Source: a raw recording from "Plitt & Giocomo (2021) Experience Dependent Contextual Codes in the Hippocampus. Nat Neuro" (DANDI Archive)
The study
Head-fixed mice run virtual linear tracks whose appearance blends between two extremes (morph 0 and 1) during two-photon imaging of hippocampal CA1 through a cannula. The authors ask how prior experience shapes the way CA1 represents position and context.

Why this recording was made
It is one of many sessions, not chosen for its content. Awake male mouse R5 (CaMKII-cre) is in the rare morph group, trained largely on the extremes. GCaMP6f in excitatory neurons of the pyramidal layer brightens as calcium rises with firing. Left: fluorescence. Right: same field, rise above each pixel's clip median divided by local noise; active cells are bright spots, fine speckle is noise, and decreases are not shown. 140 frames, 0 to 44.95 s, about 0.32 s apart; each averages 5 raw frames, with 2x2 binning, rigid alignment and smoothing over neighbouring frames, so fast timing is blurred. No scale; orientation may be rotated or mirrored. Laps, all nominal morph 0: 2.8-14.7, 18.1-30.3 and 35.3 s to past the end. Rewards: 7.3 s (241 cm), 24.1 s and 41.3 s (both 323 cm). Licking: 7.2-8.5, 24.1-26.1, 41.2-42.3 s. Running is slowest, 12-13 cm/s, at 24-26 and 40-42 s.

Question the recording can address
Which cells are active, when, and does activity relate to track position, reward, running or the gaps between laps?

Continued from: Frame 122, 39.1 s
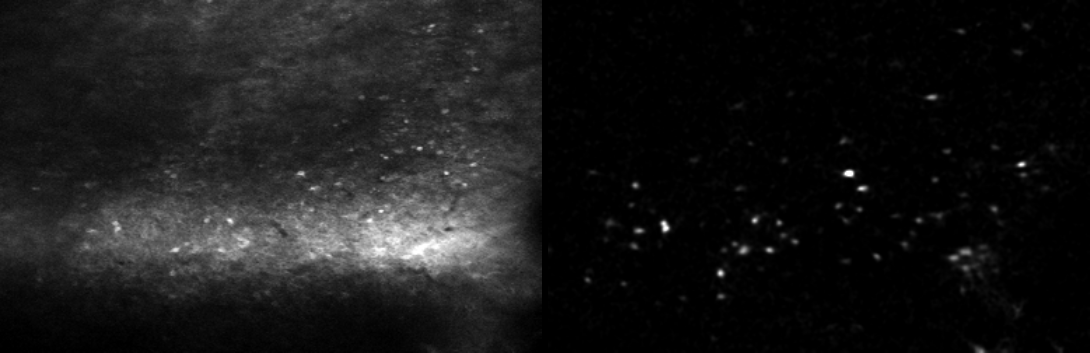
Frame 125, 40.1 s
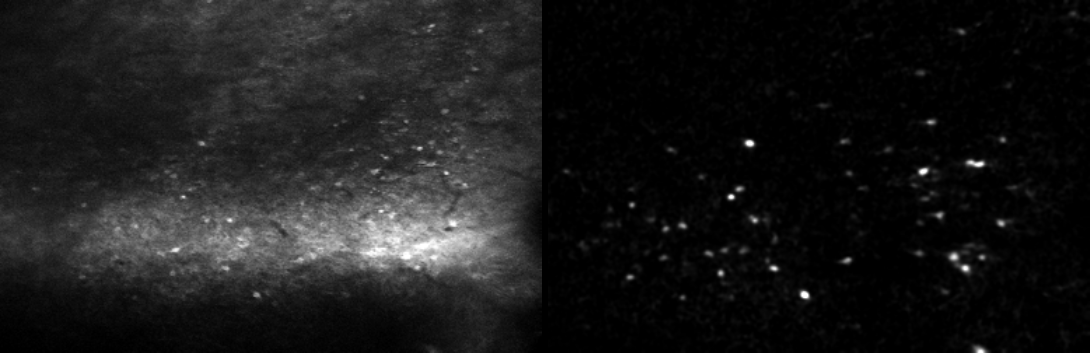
CA1 hands activity to a new ensemble as the mouse approaches the reward zone, about a second before reward and licking. The close pair near the band's upper edge fades steadily and is weak by 40.1 s, while a neuron farther above the band appears at 39.5 s and is strong by 39.8 s. Another below the band climbs from barely visible at 39.5 s to dominant at 40.1 s, as an adjoining pair and a nearby cell brighten above the band's far half. Such opposed, staggered changes fit successive place fields better than axial movement alone.

The cell below the band is not the one that dominated there before the second reward, but a soma touching it, which was dimly visible on that lap. Two touching cells therefore fire near the same stretch of track, with the balance between them reversed. A clearer repeat lies in the band: a neuron bright at 39.5 s, near 240 cm, also fired near 240 cm on the first lap and near 210 cm on the second. Reward came there only on lap one, so position explains it better than reward.

At the band's end, three compact bodies emerge while the surrounding mesh weakens. These are probably separate somata with raised calcium, so more than one cell contributes there, though a small focal shift could also sharpen them.

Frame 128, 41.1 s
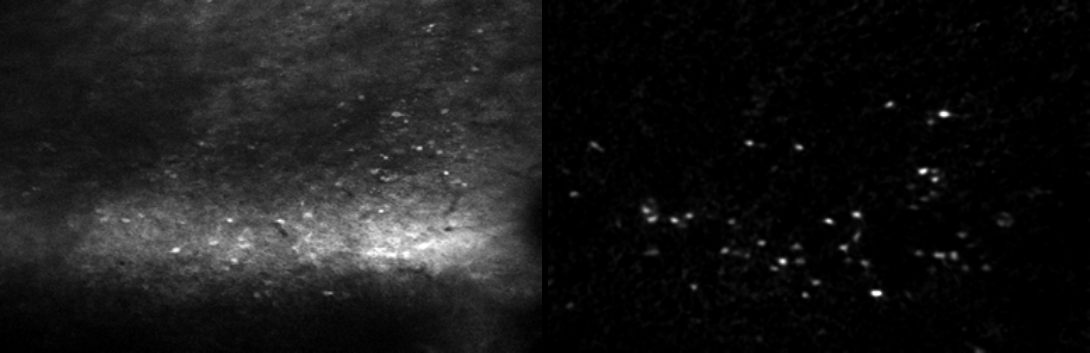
CA1 changes its active ensemble just before the third reward, while the mouse covers roughly the last 40 cm before 323 cm. The cell below the band stays strong through 40.4 s, then fades and is weak by 41.1 s. Its touching neighbour also rose and fell before the reward site on lap two, so this pair fits place fields short of 323 cm, though anticipation recurs there too.

A neuron farther along the lower edge takes over, visible by 40.7 s and dominant at 41.1 s. Far above the band, another rises similarly while its neighbour dims and the adjoining pair fades away. This upper neuron fired at the same place on both earlier laps, at 327 cm on lap one without reward and at 323 cm on lap two with it, so it is a strong candidate for a place cell with a field here. A nearby bright cell stays strong throughout, so turnover is selective. The newcomers begin before reward and licking, arguing against either as the trigger, although smoothing could mix later signal into 41.1 s.

An elongated process in the band brightens by 40.7 s with a body near its end, perhaps a soma and dendrite. The bodies at the band's end dim.

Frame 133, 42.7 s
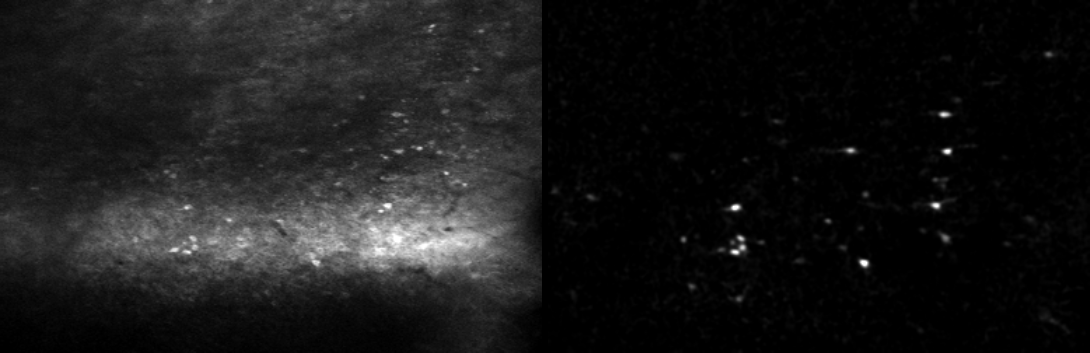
CA1 lets most of its approach ensemble decay while the mouse takes reward and licks, then brings up a compact new one as licking ends at 42.3 s. The lower-edge neuron dominant at 41.1 s holds through 41.4 s, then fades and is gone by 42.4 s, and the bodies at the band's end are nearly lost by 41.7 s. Active cells are few at 42.0 s. The exception is the neuron far above the band that was rising before reward: it peaks at 41.4 s and outlasts the others. It fired near 323-327 cm on all three laps, one of them unrewarded there, so it follows place more than reward.

Reward itself recruits little that repeats. The lap-two cell that jumped at 24.3 s stays dim, and so does the lower-edge cell that followed both earlier rewards by about half a second, which weakens a fixed reward response. Another lower-edge neuron rises by 41.4 s, weakens around 42.0 s and returns brighter.

By 42.7 s, several neurons above the band and one at its upper edge have climbed from faint at 42.4 s, two with thin processes, probably bursts invading dendrites. The upper-edge cell was also active at the second reward, some 20 cm earlier on the track. Turnover near the end of licking occurred on all three laps, but so did the return to faster running.

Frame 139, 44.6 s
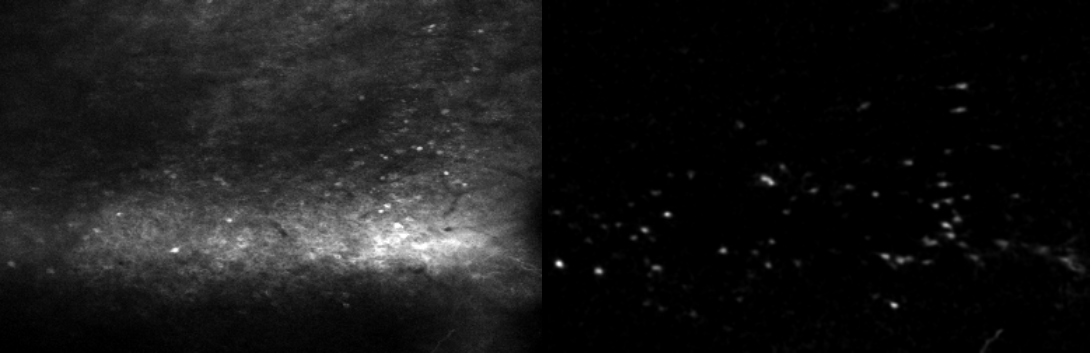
CA1 disperses the compact ensemble that rose as licking ended and moves to a broader, weaker one as the mouse runs on past the reward. The lower-edge neuron stays strong through 43.3 s and is almost gone by 44.0 s, while the cell above the band with a long process loses that process first, probably because thin dendrites clear calcium faster.

Replacements overlap. Two close neighbours above the band jump by 43.3 s, peak together near 43.7 s and are faint by 44.3 s, alongside a brief bout far above. Another cell above the band, bright around 43.0 s near 350 cm, also fired near there on the first lap, although it had other bouts between. At one end of the lower edge, a neuron rises by 44.0 s and a nearby one by 44.6 s, fitting offset post-reward fields.

From 44.0 s, mesh returns at the band's other end, then a thin process appears in the darker tissue below. Dendritic calcium is possible, but their appearance alongside many weakly raised cells makes slight axial movement a stronger contributor here. Sequential turnover recurs on every lap, while only a minority of cells return at the same place.

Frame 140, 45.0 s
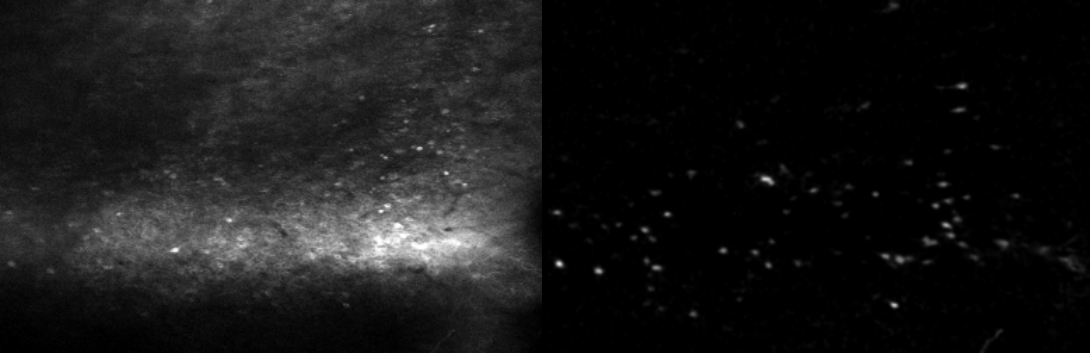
CA1 holds nearly the same broad, modestly active ensemble through the last third of a second, as the mouse runs on beyond the reward. The two neurons at one end of the lower edge stay raised, as do the cells above the band. A few cells strengthen or weaken slightly, but too little to count as a new handover. This is no evidence of a stable state: GCaMP decays slowly, and smoothing over neighbouring frames makes adjacent time points alike. The mesh at the band's other end and the thin process below it also persist, which leaves both dendritic calcium and slight axial movement open.

Across the clip, sparse sets of CA1 neurons replace one another in laps and gaps alike, without going silent or holding one pattern at reward. Most strong bouts belong to cells that do not return strongly, but a minority repeat: one far above the band fires near 323-327 cm on all three laps, rewarded or not. Position coding fits much of this, but time, speed and anticipation are not excluded.

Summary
CA1 represents the run through small, changing sets of pyramidal neurons, while most of the layer stays near baseline. GCaMP6f reports these bouts as calcium rises lasting roughly one to a few seconds, lengthened by indicator decay and smoothing. An ensemble active in the first gap (0 s) was fading before the lap began at 2.8 s. Cells then took over in staggered order through that lap, including the reward-free stretch after licking (9.4-13.9 s). The second lap showed similar handovers, with a different ensemble building during reward and licking (24.3-25.9 s). Activity continued across the lap ends at 14.7 and 30.3 s and turned over again within the gaps. On the third lap, most of the approach ensemble faded around reward, few cells were active at 42.0 s, and a new group rose by 42.7 s. The last frames held a broad, modest ensemble. Most strong bouts belonged to cells that did not return strongly; a minority repeated. Close neighbours often differed in timing, in line with other work in which nearby CA1 place cells are no more alike in tuning than random pairs [PMC12933062].

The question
Partly. Activity repeats weakly with track position: among sites active on two laps, about 30% peaked within 30 cm of each other (28 of 92 pairs, about 15 expected by chance), but laps shared no more cells than chance predicts. One neuron far above the band fired at 327, 323 and 323 cm (11.0, 24.3, 41.4 s), although lap one gave no reward there, and one in the band near 210-240 cm on all three laps (7.4, 21.7, 39.5 s). Both favour position over reward, but neither is exclusive: each had another bout after a reward. Across the population, time since lap start matched laps as well as position did. A lower-edge cell followed the first two rewards by about half a second (7.8, 24.6 s) but not the third, so no fixed reward response is shown. In other work some CA1 cells shift their fields with reward [PMC12229899]. Gaps contain active, changing ensembles, and a few cells recur at lap ends (14.9 and 30.4 s, 15.8 and 31.0 s). The mouse keeps running, so running versus rest is untested.

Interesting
1. One neuron far above the band was active in all three gaps (0-1.9, 15.8, 32.0 s) and near 320-330 cm on laps one and two (10.7, 25.2 s), but had no new bout at that place on lap three. It may have several fields or signal something other than place. Confidence is high that it is one cell, low for its tuning; its activity over many laps, gaps included, would test this.

2. Some neurons show calcium in soma and dendrites, then lose the dendritic signal first (2.3-3.9, 32.3-33.6 s). Bursts or dendritic plateaus, which can create place fields in other work, are possible. The branching neuron was active only around the first gap and lap and then stayed at baseline. Confidence is moderate for strong firing, low for plateaus. Faster volumetric imaging or intracellular recording could separate these, and would show whether new fields follow.

3. Mesh and diffuse bodies recur at or below the band's end (faintly at 8.1-9.4 s, then 24.6-26.2, 39.1 and 44.0-45.0 s), in somewhat different places and apart from the branching neuron. They could be dendritic activity from several cells or axial movement. Confidence is low; a calcium-insensitive red marker would distinguish them.

